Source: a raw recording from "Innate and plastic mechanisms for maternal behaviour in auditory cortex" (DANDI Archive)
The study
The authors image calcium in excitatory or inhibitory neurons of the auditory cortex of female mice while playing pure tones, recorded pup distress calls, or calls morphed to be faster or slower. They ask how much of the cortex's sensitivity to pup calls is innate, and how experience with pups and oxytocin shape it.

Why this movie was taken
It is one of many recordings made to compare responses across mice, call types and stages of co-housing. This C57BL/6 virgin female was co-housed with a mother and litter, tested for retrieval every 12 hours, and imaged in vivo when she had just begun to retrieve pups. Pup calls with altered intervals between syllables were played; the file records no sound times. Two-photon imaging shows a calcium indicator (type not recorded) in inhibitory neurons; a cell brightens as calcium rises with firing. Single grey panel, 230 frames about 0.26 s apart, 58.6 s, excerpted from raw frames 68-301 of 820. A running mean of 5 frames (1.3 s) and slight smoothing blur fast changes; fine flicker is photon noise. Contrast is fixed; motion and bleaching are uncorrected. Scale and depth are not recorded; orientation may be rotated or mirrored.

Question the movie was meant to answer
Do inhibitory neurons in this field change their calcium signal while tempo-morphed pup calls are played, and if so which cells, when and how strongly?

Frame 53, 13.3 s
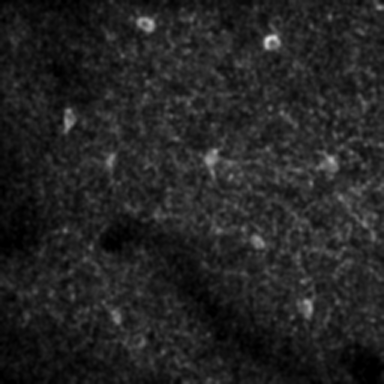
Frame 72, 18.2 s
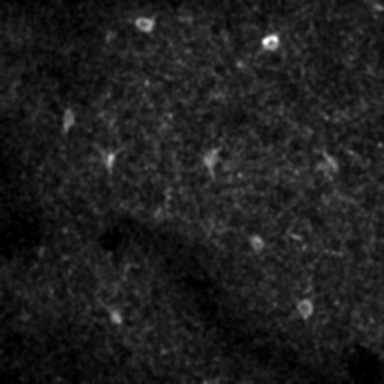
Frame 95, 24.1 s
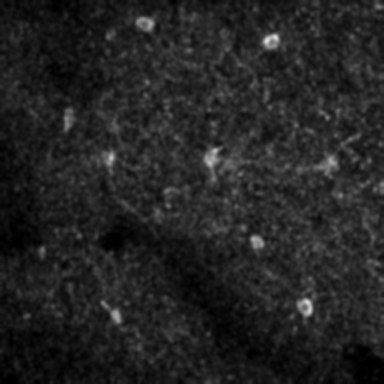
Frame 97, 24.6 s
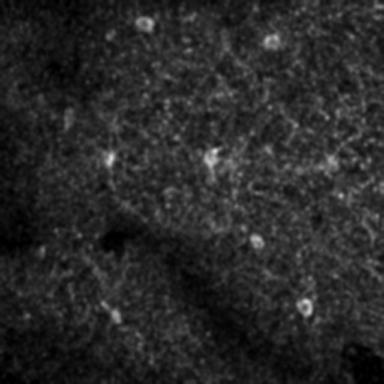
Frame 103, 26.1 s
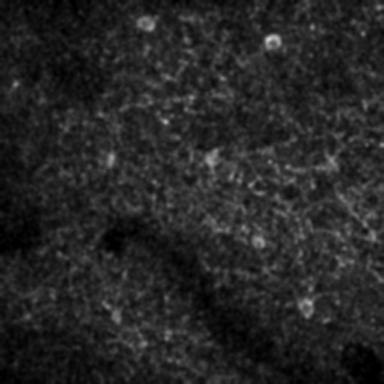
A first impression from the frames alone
An interneuron with a high resting signal dips at each neuropil rise and rebounds. The cell is near saturation between events and falls in place by about a quarter to nearly 60% in all six neuropil rises, then recovers as neuropil falls. A repeated, sign-inverted calcium response in a labelled inhibitory cell would suggest that calls silence some interneurons, as in a disinhibitory motif. Axial motion is the main competitor: the nuclear hole looks wider at each dip, and a section nearer the nuclear equator would also look larger-holed and dimmer. Saturation when bright also hides the hole, so the hole cannot settle the matter. The top left-hand ring cell changes little in the same events, which favours activity.

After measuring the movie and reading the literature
One inhibitory neuron quiets when its neighbourhood activates
In one mouse's auditory cortex, one inhibitory neuron lost calcium signal in five of six moments when the surrounding tissue lit up, and what looks like the same cell showed a weaker form of this before the mouse had any experience with pups.

What cannot be tested comes first: there are no sound times, no calcium-independent channel, no cell class and no movement record. The cause of the dips is therefore inferred.

In this field the tissue between inhibitory cell bodies brightens about every 10.24 s, presumably at calls. One of ten measured cells, a ring-shaped cell at upper right, does the reverse. It dims in five of six events; in the fifth it had already dimmed during a movement of the brain. Its correlation with neuropil is -0.73, and none of 5000 surrogates reached this after correction for picking the most negative cell. Trough depths of 12-59% are flattered by searching for a minimum: shifted times give 28% on average against 47%, p 0.062. The correlation is the stronger evidence. There is no consistent overshoot.

Could processing make it? Clipping only hides brightness, so it cannot create dips. Background subtraction does not make it (-0.66 without), nor does the five-frame mean (every fifth frame gives -0.69 to -0.76). The one-minute excerpt limits the number of events. Focus is the serious rival. In the main movie the cell's outer radius is 8.30 px dim and 8.14 px bright, its ring-shaped neighbours hold steady, and a real movement at 41-43.5 s looks different, filling the nuclear holes. I take the dips there as activity.

The baseline movie of the same mouse shows the same vessel and constellation of cells. The matching cell is again opposed to neuropil (r = -0.47, corrected p 0.011), but less firmly: it is below its median at 6 of 9 neuropil peaks, and its radius and that of one neighbour grow by about 5-6% in dim frames, so focus is not excluded there. That the behaviour precedes pup experience is likely, not proven. In four other fields none of 64 bright spots was below -0.17.

Is it a call response? In the main movie the opposition persists outside the likely call window (-0.56, p 0.002), but at baseline it does not reach significance (-0.21, p 0.19). Network-coupled and call-specific suppression both remain open; I lean slightly to the former. Disinhibition is untested, because no excitatory cells were imaged.

Interneurons suppressed by stimuli, and inhibitory types with opposed activity, are known in visual cortex (PMC9279161). The source paper could not be opened. This is one example of a known kind; the useful next step is to ask, across the tracked cells of this dataset, how many such cells exist and whether they become more call-locked.

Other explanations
1. Axial motion or focus. Main movie: constant outer radius, steady neighbours, a different-looking motion control: 5%. Baseline movie: partly open, since TR and BR radii both change by about 5-6%.
2. Background subtraction, running mean, detector or scaling. The unsubtracted signal also falls, other cells do not, frames five apart give the same r: 2%.
3. Direct, call-specific inhibition. For: 10.24 s cycle; neuropil phase similar across movies, though only two of the other five movies are clearly periodic (adjusted variance explained 0.40 and 0.48; the rest 0.13, 0.00, -0.09). Baseline off-window coupling is not significant. Against: in the main movie coupling persists off-window; at baseline the fixed call window gives 1, 1, 6, -47, -42%. About 30%.
4. Arousal or movement raising neuropil and lowering this cell. Not testable; a form of the chosen explanation.
5. Chance coincidence of slow intrinsic fluctuations. Corrected surrogate p below 0.0002 in the main movie, 0.011 at baseline: 5% or less.
6. Disinhibition of excitatory cells: untested; only inhibitory cells are labelled.

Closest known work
- Nearest opened: PMC9279161 (passages read), interneuron subtypes in mouse V1. Same: two-photon imaging of inhibitory cells; some suppressed by sensory stimuli (Sncg subclass uniformly), and types at opposite ends of one transcriptomic axis have negatively correlated spontaneous activity. Differs: visual cortex, gratings, classified cells, no pup calls, no maternal experience. Left as new: one unclassified example in auditory cortex during pup calls, seen before and after co-housing.
- PMC7591255 (abstract only): V1 VIP cells suppressed by some stimuli.
- PMC10345144 (passages read): auditory cortex after noise damage; SOM responses reduced, not a dip below baseline.
- PMC9915672 (opened, search words not found): SST and VIP stimulation in auditory cortex.
- PMC13431271 (opened, search words not found): auditory cortex in lactating mice.
- PMC7677212: source paper, could not be opened.

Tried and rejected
- Focus change in the main movie: radial profiles, frame-by-frame radius, neighbours, motion control; rejected there. The a check version for the main movie had only one bright frame and is not used; its baseline version is equivocal.
- "Nine of nine baseline peaks show a dip": dropped as search bias; against the clip median it is 6 of 9.
- Baseline coupling outside the call window: not significant.
- Hole-to-rim ratio alone: confounded by clipping (r = -0.54 with neuropil).
- A group of suppressed cells: (158,214) has putative baseline match +0.16; L69 not significant.
- One section of a check failed on a zero smoothing width and was redone in checks.

